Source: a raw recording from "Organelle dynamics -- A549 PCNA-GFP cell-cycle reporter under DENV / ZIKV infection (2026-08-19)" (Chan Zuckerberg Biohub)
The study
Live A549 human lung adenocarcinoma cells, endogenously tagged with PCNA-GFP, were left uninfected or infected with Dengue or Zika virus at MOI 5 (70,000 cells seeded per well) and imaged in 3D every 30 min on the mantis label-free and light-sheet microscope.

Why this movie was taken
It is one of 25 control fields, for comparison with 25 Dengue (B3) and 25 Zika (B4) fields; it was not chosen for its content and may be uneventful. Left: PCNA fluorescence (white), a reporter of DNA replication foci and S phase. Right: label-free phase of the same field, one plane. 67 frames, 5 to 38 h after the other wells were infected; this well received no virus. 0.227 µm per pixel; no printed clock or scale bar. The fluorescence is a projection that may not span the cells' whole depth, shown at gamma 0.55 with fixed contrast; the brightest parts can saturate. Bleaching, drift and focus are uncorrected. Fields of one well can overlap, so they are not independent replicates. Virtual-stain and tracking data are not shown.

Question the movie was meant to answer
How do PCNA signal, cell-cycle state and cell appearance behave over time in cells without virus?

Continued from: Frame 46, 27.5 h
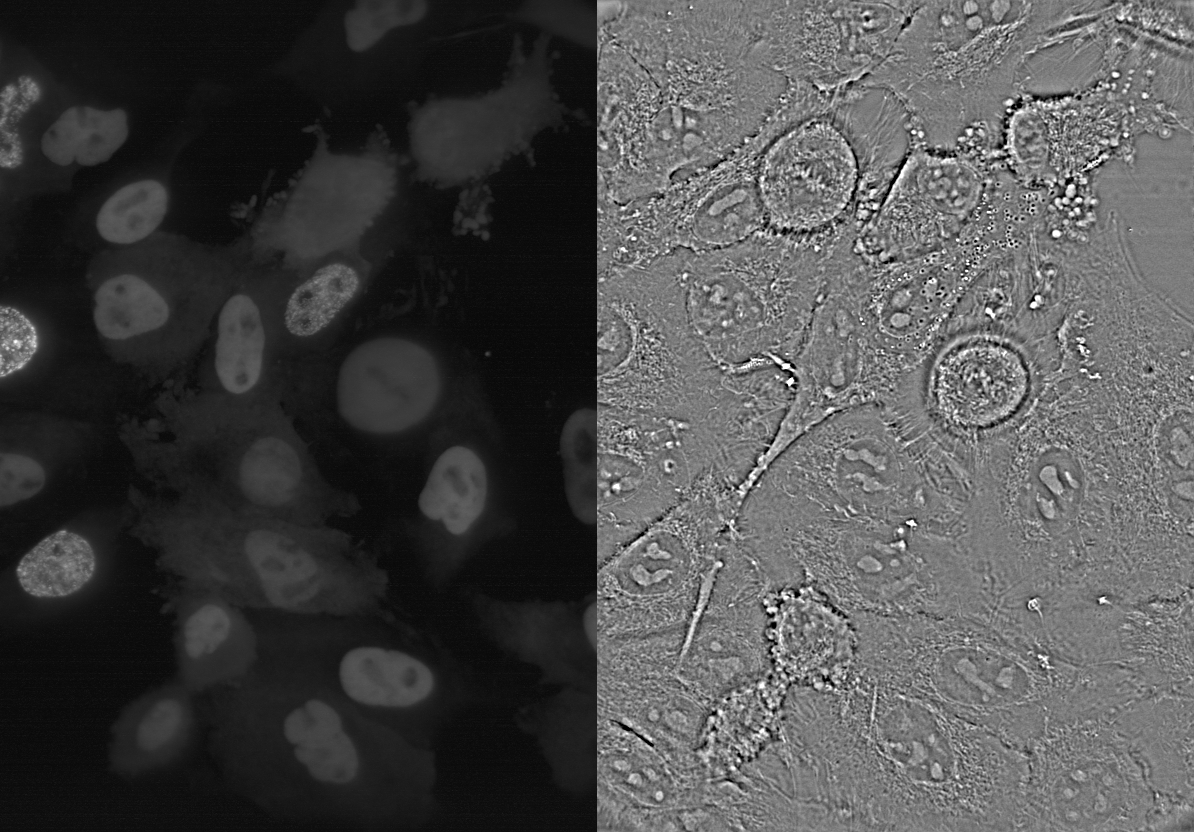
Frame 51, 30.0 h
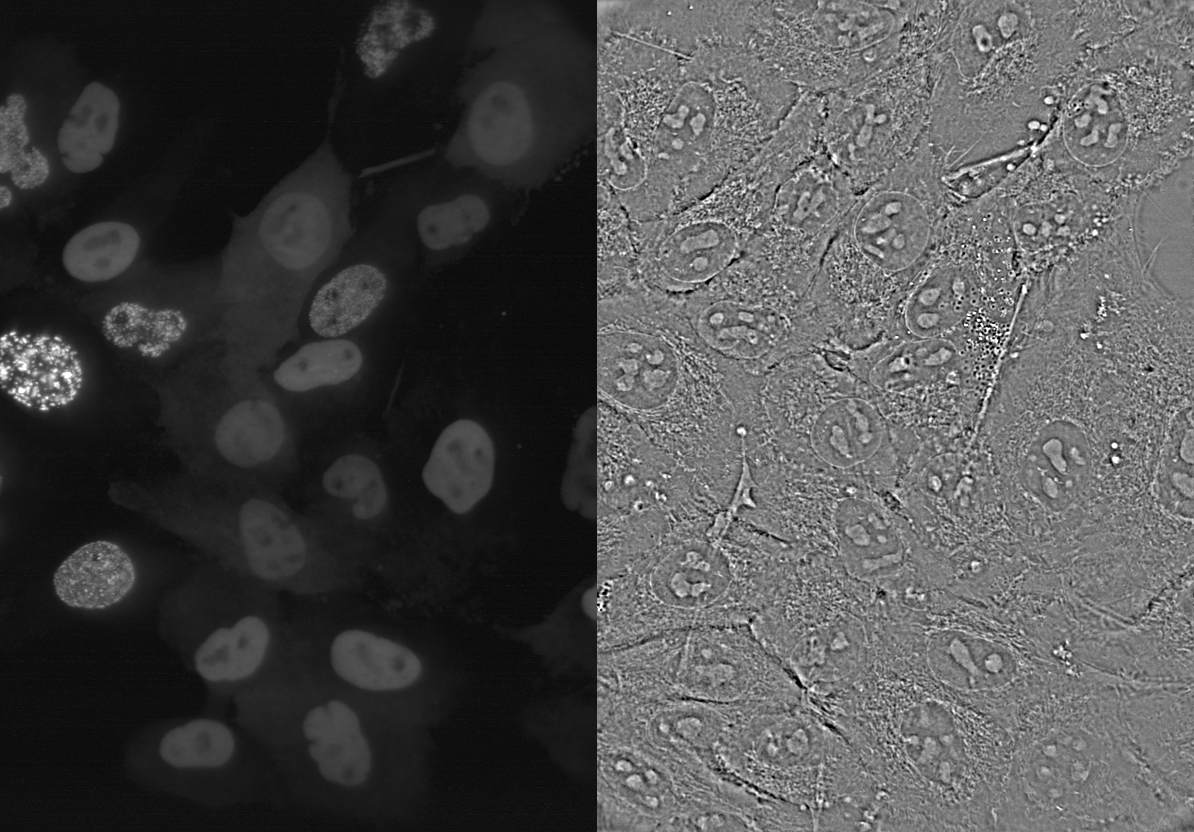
Two more cells enter S phase as the latest mitoses finish. The nucleus left of centre, the upper daughter of the left pair that cleaved by 24 h, gains faint texture by 29 h, carries bright foci by 29.5 h and separates them into clusters by 30 h, probably loading its existing clamp onto newly fired origins. Its G1 therefore took only about 5-5.5 h, half that of the vesicle-rich daughter. The nucleus at the upper edge makes the same change from about 29 h. The left-edge nucleus sharpens into large, bright clusters, suggesting late S, while the vesicle-rich daughter still has fine foci after 6.5 h.

The last presumed sister cleaves by 28 h. Its daughters flatten and regain nuclear PCNA by about 29 h. The lower nucleus first appears in separate lobes and is an indented body by 30 h, perhaps from uneven envelope assembly around the chromatin.

The uppermost cell's daughters gain modest nuclear PCNA, and a taut, signal-bearing strand between them suggests unfinished abscission. The rounded untagged neighbour has divided by 28 h, confirming mitosis.

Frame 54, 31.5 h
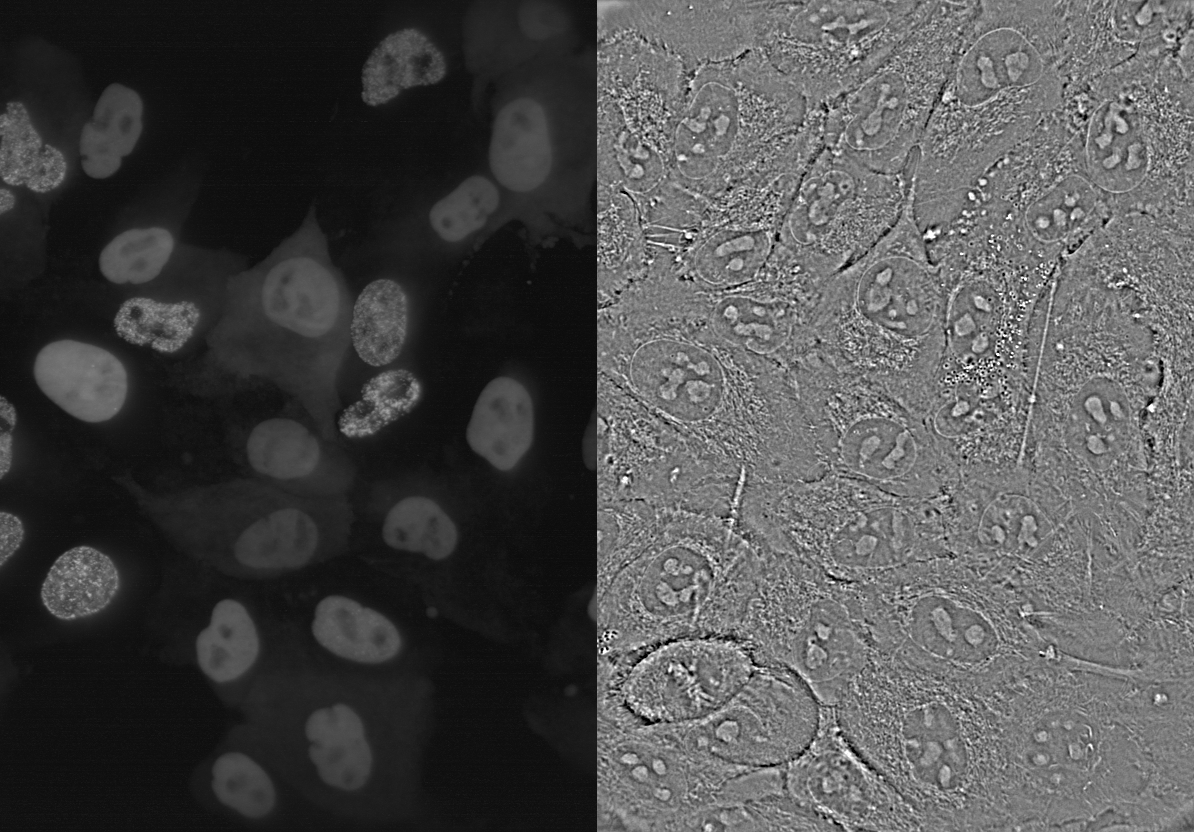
A late-S cell at the left edge ends replication. Its PCNA still sits in large, bright clusters at 30.5 h; by 31 h only scattered points remain on a raised diffuse background, and by 31.5 h the nucleus is smooth, bright and in G2. Clamps again seem to be unloaded in near synchrony and kept in the nucleus.

The smooth nucleus just below the vesicle-rich daughter goes the other way. It is the second daughter of the left pair, and by 31 h it carries nucleus-wide foci around dark nucleoli, so it enters S phase after a G1 of about 7 h, some 1.5 h behind its sister. The vesicle-rich daughter still carries fine foci after about 8 h, while the earlier entrants keep replicating.

The uppermost cell's daughters lose the strand between them by 31 h, one drawing in its tail, which suggests completed abscission or a retracted fibre. The last sister's indented daughter nucleus fills out, consistent with late reshaping after mitosis.

At the lower left, an untagged cell enters mitosis: its nucleoli fade by 31 h, and at 31.5 h its contracted body holds a bright central band, probably chromosomes at a metaphase plate, although it has not rounded fully. The adjoining untagged cell keeps its nucleolus.

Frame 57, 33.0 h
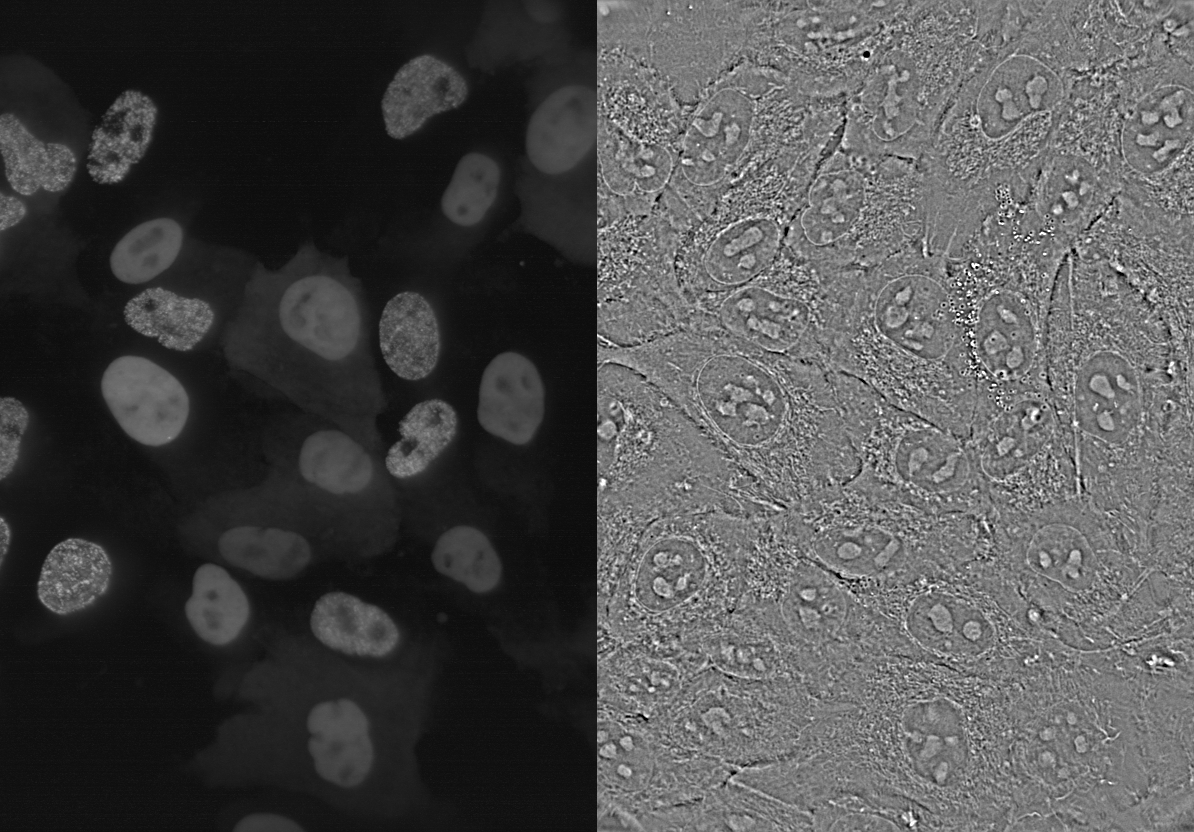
Two more cells leave G1 and start replicating. The smooth nucleus beside the lobed one at the upper left loads PCNA into foci by 32 h and separates them into brighter clusters by 33 h, about six hours after that neighbour. Its birth at the upper edge, about 22-23 h, gives a G1 of roughly 9-10 h. A nucleus toward the lower centre makes the same switch from near-smooth to nucleus-wide foci around dark nucleoli by 32 h. In the nucleus left of centre, the bold early foci have softened into a denser, finer texture, as they did in the first two entrants soon after S entry, perhaps as more origins fire. In the lower-centre nucleus the foci fade by 33 h as its nucleolar edges blur, so focus probably explains that case.

The untagged cell at the lower left completes mitosis: two smaller bodies replace it by 32 h, and by 33 h small nuclei with nucleoli lie in flat cells there. Its adjoining partner kept a nucleolus at 31.5 h and shows no clear division.

The cell nearest the lower left edge coarsens its foci, suggesting mid S, while the latest finisher stays in G2 about 2 h after its exit. The vesicle-rich daughter still replicates after 9.5-10 h.

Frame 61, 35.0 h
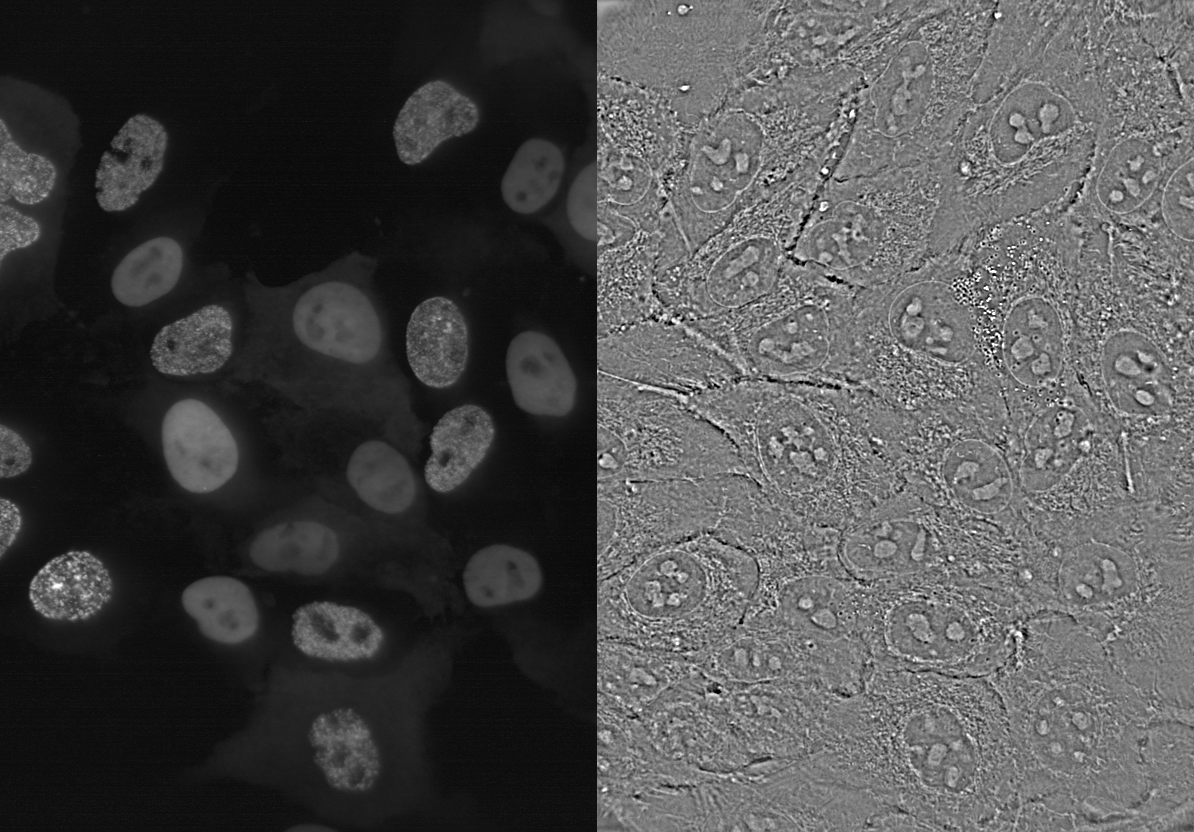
The lowest tagged cell enters S phase. It is the lower daughter of the second filmed division, born by 17 h, so its G1 lasted about 17.5 h. Its nucleus is smooth through 34 h, carries PCNA foci by 34.5 h and has nucleus-wide clusters around dark nucleoli by 35 h, again fitting clamp loading from an existing pool within about half an hour. Its sister, now near the right edge, is still smooth 18 h after birth, so G1 is long in this family and differs widely between families. In the lower-centre nucleus, foci regain sharp contrast from 34 h and replication continues.

The replicating cell near the lower left edge gathers clamp into large, bright clusters, suggesting late S, while the vesicle-rich daughter only begins to show brighter points after nearly 12 h. The latest finisher remains in smooth G2 about 4 h after its exit.

The untagged partner at the lower left does enter mitosis: flat with nucleoli at 33 h, it is rounded on retraction fibres at 34 h, with a central band probably of condensed chromosomes. By 34.5 h it has flattened, and two faint nuclei there at 35 h suggest completed division.

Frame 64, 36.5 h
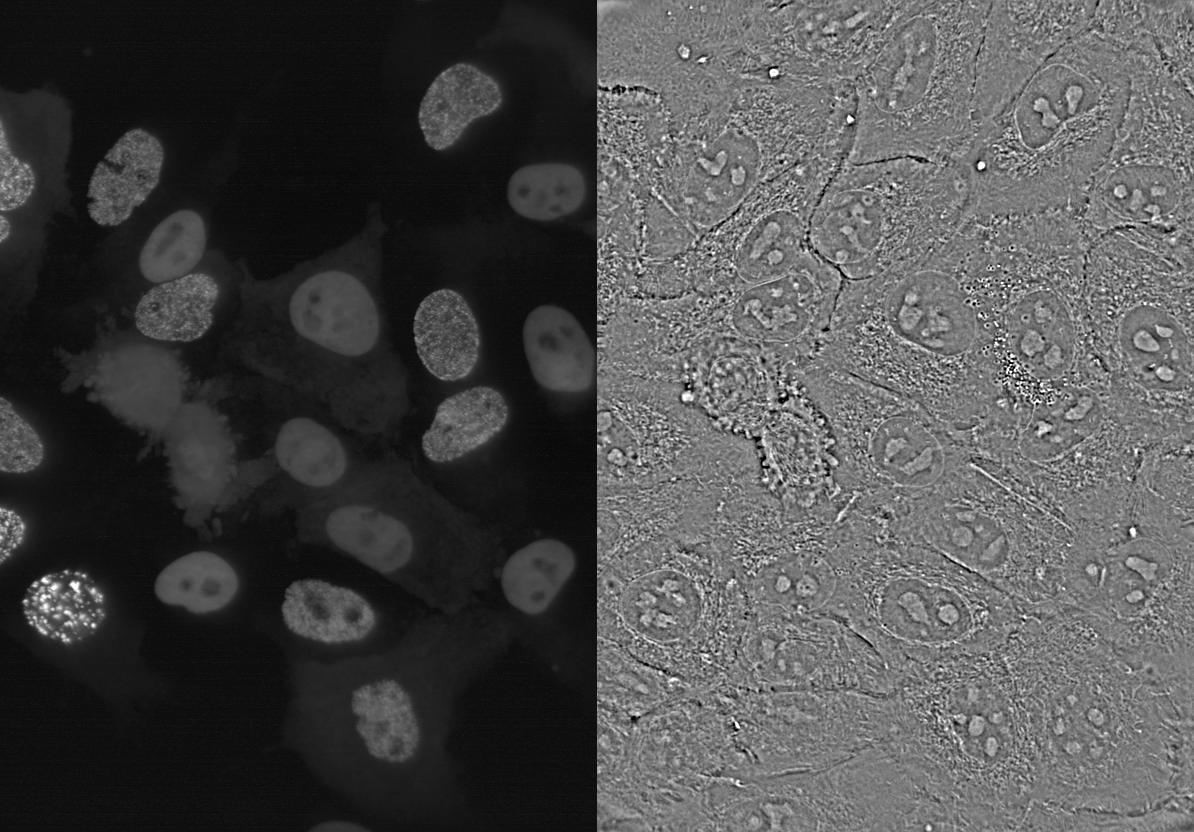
The latest S-phase finisher divides after a G2 of about 4-4.5 h, within the range of the earlier divisions. At 35 h its PCNA is still confined to a bright, intact nucleus. By 35.5 h clamp fills a spindle-shaped cell that is still drawing in on retraction fibres, so the envelope opened before rounding was complete, as in the central cell. By 36 h two blebbing daughters have separated, and by 36.5 h they flatten and push out ragged processes. PCNA remains even and dim in both, so nuclear import is not yet evident.

The cell near the lower left edge advances deeper into late S, its clamp gathering into fewer, very bright clusters on dark nucleoplasm, with no terminal release yet. The lowest tagged cell keeps its foci, supporting S-phase entry. The vesicle-rich daughter still has mostly fine foci after about 13 h, coarsening only slowly. Several filmed daughters still have smooth nuclei without foci, including one from the second division, now about 19.5 h old.

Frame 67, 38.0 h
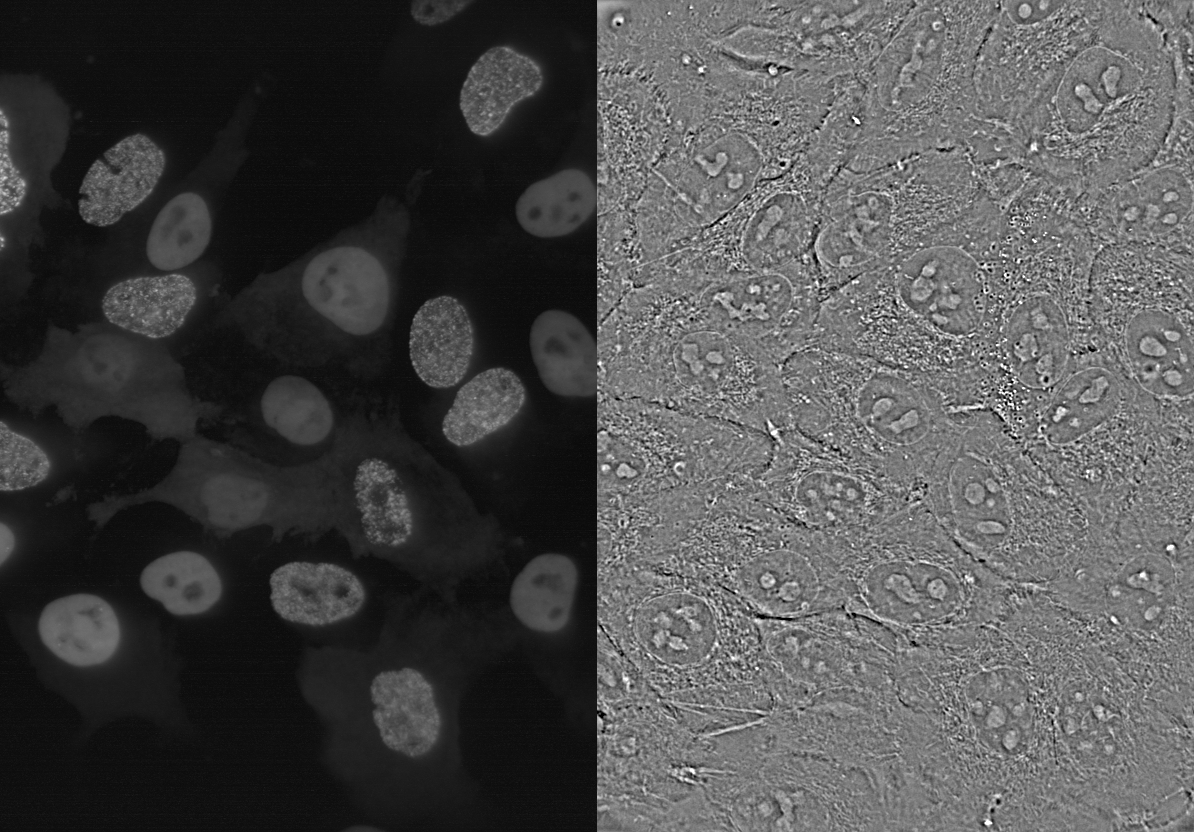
Two cells finish replication as another begins it, so the uninfected population is still cycling when filming ends at 38 h. The late-S nucleus near the lower left edge drops its large PCNA clusters between 36.5 and 37 h, leaving a few points in a bright, smooth nucleus; it was already replicating when it entered the field at 21 h, so its S phase lasted about 16 h or more. Its neighbour at the edge makes the same switch from 37 to 37.5 h, and the part in view is smooth by 38 h. Both fit terminal clamp unloading and entry into G2.

The smooth nucleus to the right of the new lower daughter does the reverse: by 37.5 h its PCNA has gathered into bold foci around dark nucleoli. It is the lower daughter of the central pair, born by 23.5 h, so its G1 took about 14 h; its sister is still smooth. Another tagged nucleus, toward the upper left, has stayed smooth without dividing since it entered the field at about 12.5 h. Its PCNA level and size match G1 rather than G2 nuclei, so it is probably in a very long G1 or quiescent.

The new daughters spread and re-form nuclei with nucleoli. PCNA is modestly enriched in the lower from 37 h and the upper from 37.5 h, but remains low in both. The vesicle-rich daughter still replicates after about 14.5 h, so its S-phase length remains unmeasured.

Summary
These A549 cells cycle asynchronously while crawling and filling the gaps in their sheet. PCNA marks each stage because it is loaded onto DNA at replication forks and unloaded when they finish. Two neighbours, probably sisters, changed smooth nuclear PCNA into foci by 7.5 h. Their foci coarsened by 21.5 h and dispersed at about 22.5-24 h, giving S phases of roughly 15.5 and 16.5 h; a third cell replicated for at least about 16 h. The two divided at about 27-28 h. Filmed G2 phases lasted about 3-7.5 h. At mitosis the nuclear envelope opened, PCNA spread through a rounding cell, and two blebbing daughters usually appeared within an hour, as at 13.5 h. Daughters respread and slowly regained nuclear PCNA. G1 varied most: filmed daughters entered S phase about 5.5, 7, 10, 14 and 17.5 h after birth, and one was still smooth after 21 h. Tagged nuclei rose from about 9 to about 22, roughly half of them replicating at 38 h, through division and immigration.

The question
The movie answers this partly. PCNA pattern follows cycle state well: foci at 5 h, even whole-cell signal at division (13.5 h), large late-S clusters beside smooth G2 nuclei (21.5 h), and mixed states at 30 and 38 h. A smooth nucleus alone could be G1 or G2; its history decides. With the display gamma undone, smooth G2 nuclei were roughly twice as bright as most G1 daughters and often larger, and G2 levels late in the movie were close to early ones, so bleaching does not dominate, though projection depth limits exact values. Cells remain mostly flat, with clear nucleoli, rounding and blebbing during division; no clear death was noted. Untagged cells can be followed only in phase. One field gives few complete cycles and cannot establish a population baseline or show a viral effect.

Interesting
1. S phase was long but ended abruptly: clusters lasting hours dispersed within about 30-60 minutes, while PCNA stayed nuclear. Two complete S phases in another field of this well took about 14 and 15 h, against 7.2 h in HeLa (PMC3447815), so the length is not peculiar to this field. Near-synchronous fork termination and clamp unloading could explain the ending; I am confident of the pattern, less of the cause. EdU pulses, ATAD5 depletion, faster imaging, and untagged or low-light controls would test mechanism and duration.

2. G1 length separated families, and sisters matched only loosely: 5.5 and 7 h in one pair, 17.5 and more than 21 h in another, 14 and more than 14.5 h in a third. One tagged nucleus stayed smooth without dividing for more than 25 h. In other work, sisters often differ in G1 length (PMC5464964), and about a fifth of A549 cells leave mitosis with low CDK2 activity, a state reduced by p21 knockdown (PMC11876327). Lineages are fairly secure; the cause is unseen. Tracking many known sisters with CDK2 and p21 reporters would test this.

3. Daughter families regained nuclear PCNA at different speeds, some clearly within an hour and others only weakly after more than two. Import, clamp amount or cell thickness could differ. The variation is fairly secure, its cause uncertain. Volumetric nucleus-to-cytoplasm ratios with an NLS import reporter and an envelope marker would separate these.

